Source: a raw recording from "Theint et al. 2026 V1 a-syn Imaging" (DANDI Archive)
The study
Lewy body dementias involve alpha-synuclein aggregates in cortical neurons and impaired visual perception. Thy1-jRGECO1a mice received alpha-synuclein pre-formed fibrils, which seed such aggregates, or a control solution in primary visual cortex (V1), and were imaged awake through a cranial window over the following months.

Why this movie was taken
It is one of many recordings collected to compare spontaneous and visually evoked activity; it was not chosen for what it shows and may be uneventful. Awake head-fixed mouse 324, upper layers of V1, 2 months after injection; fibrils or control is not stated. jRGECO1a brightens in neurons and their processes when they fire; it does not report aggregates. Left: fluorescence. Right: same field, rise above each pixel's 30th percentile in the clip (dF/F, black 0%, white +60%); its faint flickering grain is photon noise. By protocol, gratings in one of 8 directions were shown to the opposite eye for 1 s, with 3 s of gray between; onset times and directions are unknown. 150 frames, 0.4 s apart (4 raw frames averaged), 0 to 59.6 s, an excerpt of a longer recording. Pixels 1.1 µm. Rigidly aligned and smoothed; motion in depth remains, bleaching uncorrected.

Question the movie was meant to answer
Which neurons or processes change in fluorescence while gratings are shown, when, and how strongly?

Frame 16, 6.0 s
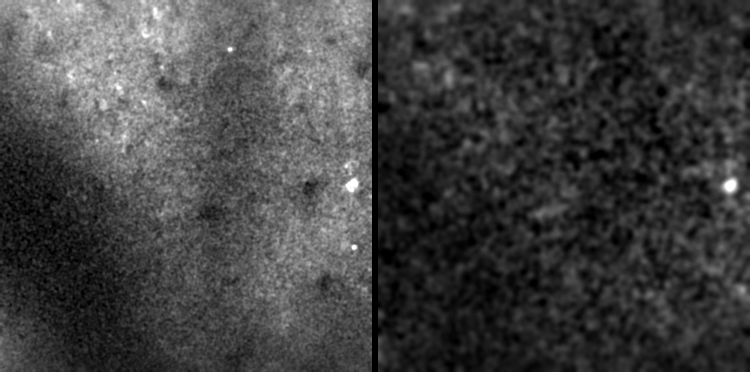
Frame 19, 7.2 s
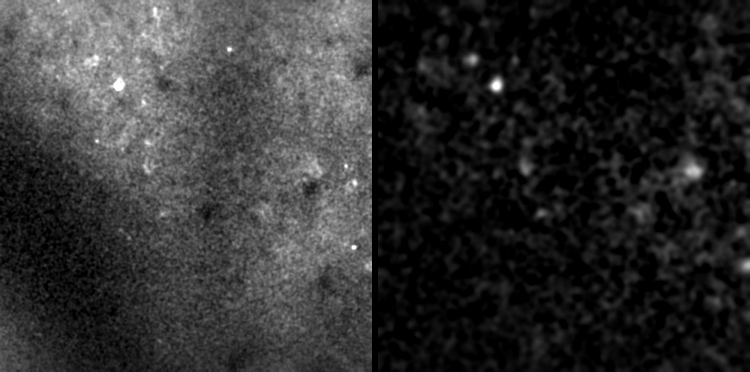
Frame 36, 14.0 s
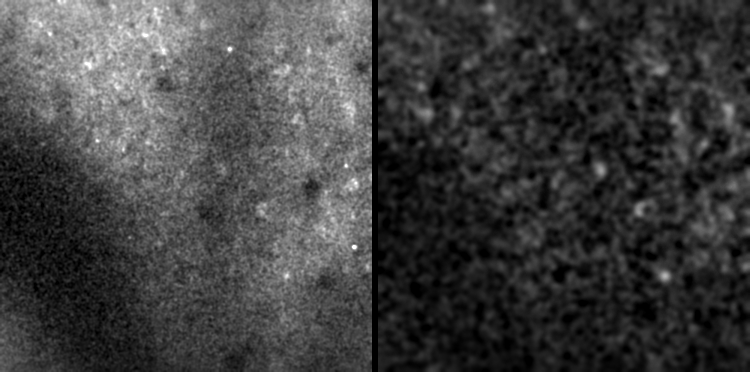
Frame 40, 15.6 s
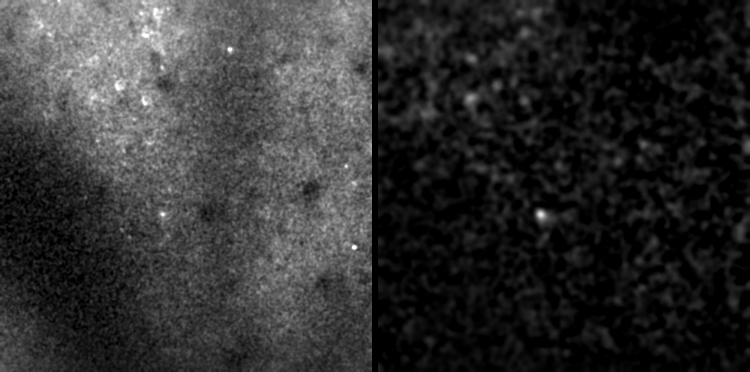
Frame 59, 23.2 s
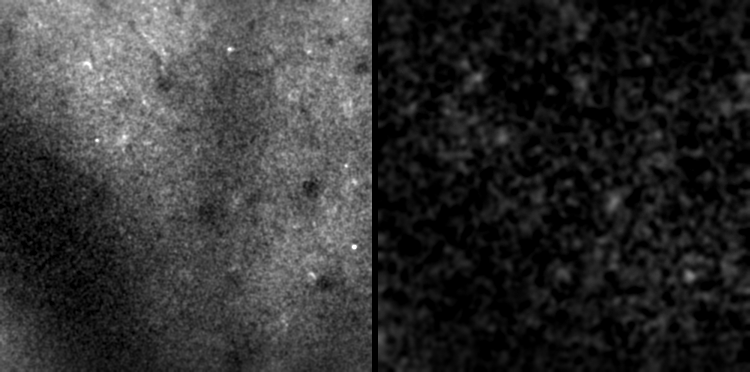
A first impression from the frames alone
A gap-side patch recurs in four consecutive grating cycles, after the neuropil peak. Seen: a patch at one site beside the gap rises weakly at 3.2 s, strongly at 7.2 and 11.6 s and weakly with a thin branch at 15.2 s. These times are about 4 s apart and each follows the neuropil peaks near 2, 6, 10 and 14 s by 1.2-1.6 s. It is inconspicuous at 4.8, 6.0, 8.4, 10.0 and 13.6 s. It is strong again at 35.2-36.0 s, 1.2-2 s after the 34.0 s peak. The notes linked 7.2, 11.6 and 35.2 s as repeats but not as a series. It also appears at 32.4 and 37.2 s, so the lock is imperfect. Established: jRGECO1a clears well within 1 s in these mice, so the lag is not just slow decay. Inference: this could be a late or offset response of a soma or dendrite. If the gap is a vessel, its dilation after each grating could instead move a process into focus, with similar delay.

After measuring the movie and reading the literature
A neuron beside a vessel fires in bouts
What is probably one nerve cell, or two side by side, next to a small dark hole that may be a blood vessel lit up late in 5 of 15 grating cycles, but it also lit up between them, so a link to the gratings is not established.

The patch is real; a tie to the gratings is not shown. Tissue fluorescence recurs about every 4 s, near 2, 6, 10 s and on to 58 s, a clock for the unrecorded gratings. The patch sits at (313,169), above a round dark spot that is probably a vessel (inferred; no dye). It rises 31%, 36% and 39% above its surroundings at 7.2, 11.6 and 35.2 s (z 4.4-5.5). The rises at 3.2 and 15.2 s that complete the 'four consecutive cycles' are weak, 16-17%, and pass only a looser threshold.

Late in the cycle, 5 of 15 cycles exceed 15% and 3 of 15 exceed the stricter threshold. The other ten are quiet there, and events also fall at 32.4 and 37.2 s. The cycle average is not significant (p = 0.32; best phase 0.19). A run of four has p = 0.02-0.03 at the reader's phase, chosen after seeing the data, and 0.27 at any phase; 7 of 89 other sites show such runs. Without background subtraction this site follows the early neuropil instead. Late-only sites are no commoner than chance here or in four other movies, though late activity of any kind is commoner in two of them.

The patch is most likely a neuron, about 80%. It is soma-sized, shows a ring with a dark centre in several frames and falls within 0.8 s, so the lag is not slow indicator decay (published half-decay 110-180 ms). Its two lobes vary separately (z about -3 and +3), so two sources may be merged.

One result goes against this reading. The dark spot looks smaller when the patch is bright: r -0.45 for area, -0.33 for its lower half, which lies away from the patch. In the five active cycles the lower half loses 58 of 460 px (p 0.06, the floor for five); in ten quiet cycles it does not change. That is the opposite of dilation and does not recur with every grating. Light from the cell or a branch encroaching on the rim would do it, but narrowing, displacement or depth motion is not excluded (10-12%); image sharpness also correlates weakly (r 0.27).

Averaging to 0.4 s and alignment could blur timing and depth motion but would not create a soma-shaped 36% rise. The excerpt holds 600 of 1500 raw frames, 15 cycles over eight unknown directions, so apparent runs come easily and a tuned cell cannot be tested. The full recording with stimulus times would decide.

The preprint could not be opened. Gray-period firing of V1 layer 2/3 cells after gratings is known (PMC10849505; PMC4537103). Nothing new is established.

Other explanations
1. Offset or late visual response, direction-tuned (about 30%). For: the three strongest events fall 1.2-1.6 s after the nominal neuropil peak, inferred to be after grating end; fixed-phase run p 0.02-0.03. Against: 10 of 15 cycles quiet, off-phase events, fold p 0.32; in the unsubtracted trace this site follows the early neuropil (early p = 0.002, late p = 0.24). With 8 unknown directions and 15 cycles a tuned cell could look like this.
2. Vessel dilation after each grating (about 3%). Against: no gap change in the 10 quiet cycles (area -1 +/- 25 px, rim +0.7 +/- 1.0%) and the wrong sign in active ones. Core and lower-half brightness unchanged in events (z 0.8, -0.4); far rim brighter, z 2.2.
3. Vessel narrowing, local displacement or depth motion bringing the cell into focus (about 10-12%). For: full gap area -118 px and lower half -58 px in active cycles (both p 0.06); folded area is lowest at the patch's phase (622 vs about 690 px); sharpness correlation r 0.27, up to 0.31 at +0.4 s. Against: two other vessel-like spots do not change with it, one-frame 36% peaks, and the gap effect is absent in quiet cycles.
4. Two cells or cell plus process merged (about 50%, compatible with the best explanation): lobe residual z -3.3 at 11.6 s, +2.8 to +3.0 at 35.2-36.0 s. Then the repeats need not be one source.
5. Noise, saturation or neuropil bleed: unlikely for the three main events (z 4.4-5.5, soma-like shape).

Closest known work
PMC10849505 (passages opened), nearest: two-photon layer 2/3 of awake mouse V1; a subpopulation fires about 300 ms after gray onset following a grating sequence. Same: firing in gray after gratings. Differs: 250 ms gratings in sequences, several hundred trials, known timing.
PMC4537103 (passages opened): awake V1 layer 2/3 neurons fire 0.4-2 s after a grating flash; 36 late-spiking versus 11 early. Differs: 17-50 ms flashes, no evident late field potential for flashes over 200 ms; it separates this from the 'well-known OFF response'.
PMC6181368 (passages opened): Thy1-jRGECO1a half-decay 110-180 ms by line.
PMC11039481 (passages opened): illusion responses delayed by tens of ms; not a match.
PMC5519560 (abstract only): grating-driven V1 neuropil more reliable than nearby somata.
Left as new: nothing established.

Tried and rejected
Slow indicator decay as cause of the lag. Dilation: full area, spill-limited lower half, fixed and relative thresholds, far rim, with active and quiet cycles apart and two other dark spots as controls. Drift and sharpness proxies; two of the three reference bright spots are saturated in nearly all frames and are weak controls. Five sites at the same lag with p < 0.05 did not hold up in a post-hoc per-cycle late-window test (late-only 3 of 90) or in unsubtracted traces (1 of 90), so background subtraction may create late peaks; one site, (278,312), remains a weak late candidate (uncorrected p 0.017 subtracted, 0.0495 unsubtracted). Matching the cell in 1-month fields failed. Corrections to my first draft: 7 other sites, not 8, show such runs; the late-window test was not planned in advance; the gap is not free of cycle modulation.

